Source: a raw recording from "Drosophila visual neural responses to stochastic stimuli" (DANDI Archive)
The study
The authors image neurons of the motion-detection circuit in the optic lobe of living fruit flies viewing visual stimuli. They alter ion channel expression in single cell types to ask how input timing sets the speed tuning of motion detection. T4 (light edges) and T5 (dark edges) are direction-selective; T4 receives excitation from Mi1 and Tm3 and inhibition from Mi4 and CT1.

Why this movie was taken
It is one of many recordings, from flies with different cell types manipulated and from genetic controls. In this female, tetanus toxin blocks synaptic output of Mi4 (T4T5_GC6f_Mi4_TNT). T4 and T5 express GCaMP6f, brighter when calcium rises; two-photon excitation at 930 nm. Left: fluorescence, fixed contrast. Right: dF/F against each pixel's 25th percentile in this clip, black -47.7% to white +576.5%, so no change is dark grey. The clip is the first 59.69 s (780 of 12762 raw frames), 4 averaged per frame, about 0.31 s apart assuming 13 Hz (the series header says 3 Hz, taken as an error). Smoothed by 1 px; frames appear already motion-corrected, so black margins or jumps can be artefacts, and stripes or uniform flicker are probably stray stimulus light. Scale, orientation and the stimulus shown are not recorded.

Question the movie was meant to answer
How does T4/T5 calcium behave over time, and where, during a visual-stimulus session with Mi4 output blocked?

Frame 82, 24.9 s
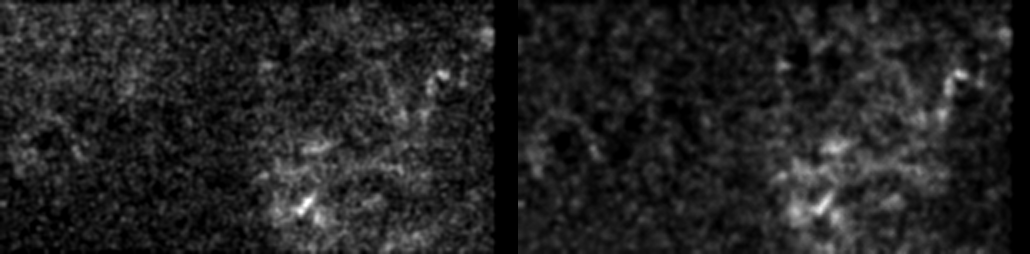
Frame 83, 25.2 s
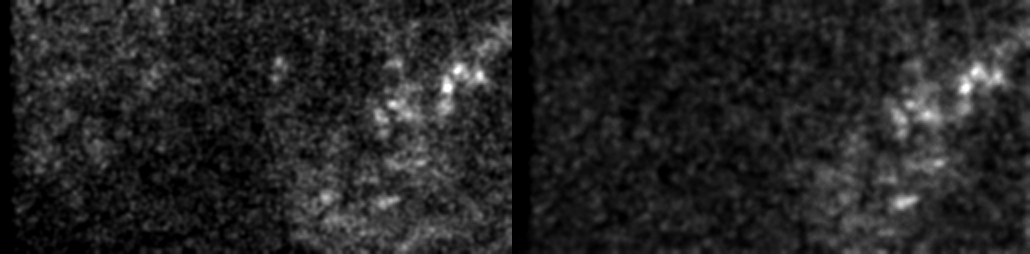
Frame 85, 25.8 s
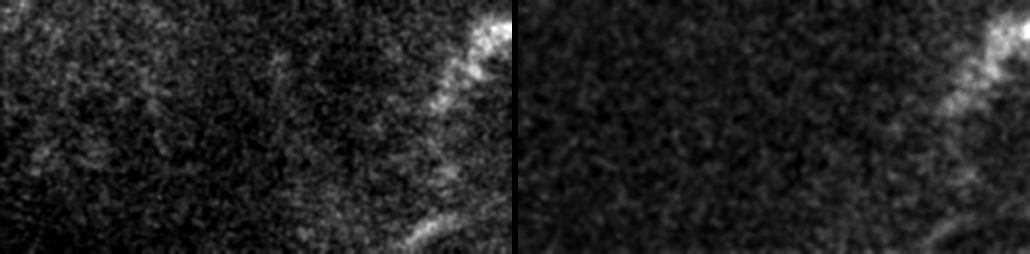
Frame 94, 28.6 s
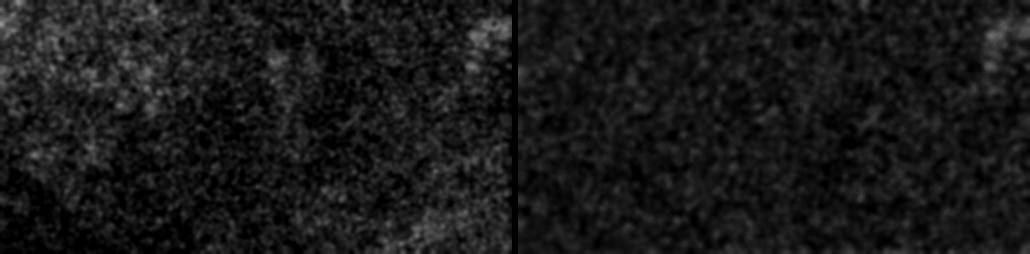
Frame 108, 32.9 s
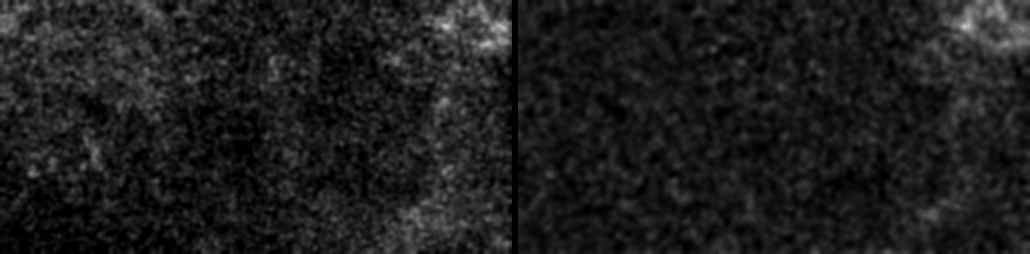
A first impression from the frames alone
A far-corner site responds at the wrong place in the sweep, as if it belongs to another part of the retinotopic map. Seen: the spot lights at about 21.5 s, some 1.6 s BEFORE the outward (probable dark-edge) wave starts beside the patch. It returns weakly at about 48.9 s, roughly 1 s AFTER the inward wave has reached the patch. A site at the far edge of one continuous map should do the opposite: late in the outward wave and early in the inward one. Arithmetic on the noted times: if two equal-speed sweeps run in opposite directions, the outward time plus the inward time should be the same for every map position. The patch gives 23.1+47.4=70.5 s, the far edge about 25.5+45.2=70.7 s, and the spot 21.5+48.9=70.4 s. The spot therefore fits the sweep, but with a receptive field beyond the patch side. Inference: the plane may cut a second or inverted map (another neuropil, such as across the inner chiasm), or a cell body or neurite displaced from its column. It is also active for both directions (weaker inward) and lasts over 2 s, unlike its neighbours.

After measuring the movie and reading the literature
A corner spot glows out of sweep order
In one fly's motion-vision centre a small spot at the edge of the picture glowed before a wave of activity entered from the far side, and again, more weakly, after a return wave had left; whether it views another part of the scene or was simply active on its own cannot be decided from two events.

The decisive test, whether the spot keeps a fixed phase over many repeats, cannot be run: the clip holds one matching sweep in each direction and no stimulus log. What follows concerns one spot, in one fly, with two clear events.

As an edge presumably crosses the fly's view, T4 and T5 calcium travels along a curved path. Two waves run left to right and two back. For each place, outward plus return time is constant (46.91 s, sd 0.16; 71.18 s, sd 0.29), as expected of an ordered map swept both ways at one speed.

A compact spot at the upper right edge breaks that spatial order. It lights at 21.5 s, before the second wave enters at the left, for about 2.8 s, and again at 49.5 s, at 0.43 of the strength, after the return wave has left. It differs in shape and position from the in-order activity just below and survives separation from it (z 31.4 and 10.9). Landmarks do not shift, apart from a small brightening of a lower band in event 1. The observation is real. Projection is not involved, since this is a single plane; averaging four raw frames can blur times by 0.3 s but cannot create a 3 s spot. Excerpting does matter: the first minute holds too few repeats, the baseline percentile affects only the right panel (I used the left), and the frame edge cuts the spot.

Its meaning is open. Onset and peak times obey the map's sum rule within 0.25 s, and such a strict match fills only 1.5% of off-sweep frames, which favours a receptive field beyond the patch side. But the centroid misses by 1.4 s, the spot is silent in three of five expected windows unless it answers one polarity only, a marginal event at 40.6 s fits no sweep, and it lasts several times longer than its neighbours. I put a displaced T4/T5 neurite, cell body or neuropil sliver at 40% and unlocked activity at 37%. An inverted second map is less likely: one spot has no order to invert, and EM places the inversion between medulla and lobula.

No other movie repeats the paired timing (0 of 5). Another Mi4-blocked fly has two early corner events a cycle apart, on different pixels and without a return response. Both controls were too cluttered to score, so no link to Mi4 can be claimed. Isolated components occur in all six movies.

The source paper could not be read. The nearest opened study, PMC8769539, maps T4/T5 tuning with edges and, in the passages read, shows no such site. Averaging the remaining raw frames against the stimulus log would settle it.

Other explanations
1. Slow or irregular activity not locked to the edge (spontaneous, arousal- or movement-linked), about 37%, hardly separable. FOR: 2.8 s and 1.2 s long against 0.62 s; marginal 40.6 s event; absence in 3 of 5 windows; isolated compact events that do not recur elsewhere (rec_15982740). AGAINST: onset and peak match in both clear events.
2. A second map cut by the plane (medulla or lobula dendrites), possibly in opposite order, about 10%. FOR: mixed dendritic subtypes could respond in both directions. AGAINST: a single spot has no internal order, so inversion is untestable; EM (PMC6797552) puts the inversion between medulla and lobula, while medulla-lobula plate and lobula-lobula plate axons keep the axis.
3. Axial motion, about 10%. FOR: the spot is cut by the frame edge; jumps occur at 24.6-25.2 s; the lower band brightens slightly in event 1 (45.3 against 39.8 +/- 5.1). AGAINST: other landmarks unchanged in both events; onset precedes the jumps by 3 s.
4. Another stimulus element such as an epoch onset, about 3%: it would have to spare W1 and W3. Noise is excluded for event 1.

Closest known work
Nearest opened: PMC8769539 (passages), T4/T5 GCaMP6f in the lobula plate with moving ON and OFF edges and retinotopic tuning maps. Same: cells, indicator, kind of stimulus. Differs: no Mi4 block, and no isolated out-of-order site in the passages read. PMC6797552 (passages): EM of the second chiasm; says which projections keep or invert the map, without responses. PMC5047565 (passages): topographic T4/T5 axon responses to gratings; no edge-timing map. PMC12488493 (abstract only): eye structure and T4/T5 organisation. What is left as new: one unexplained spot with two events.

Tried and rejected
Sum rule by centroid: misses by 1.4 s. Spot in all five expected windows: silent in 3. Second right-edge site (y 48-62) of opposite polarity: only z 2.5 and 1.5, dropped. Lateral and axial motion: no sign except the small lower-band rise. Same-pixel recurrence or return phase of the rec_15982740 corner sites: not found. Displaced T4/T5 sites in print: none found in searched abstracts.

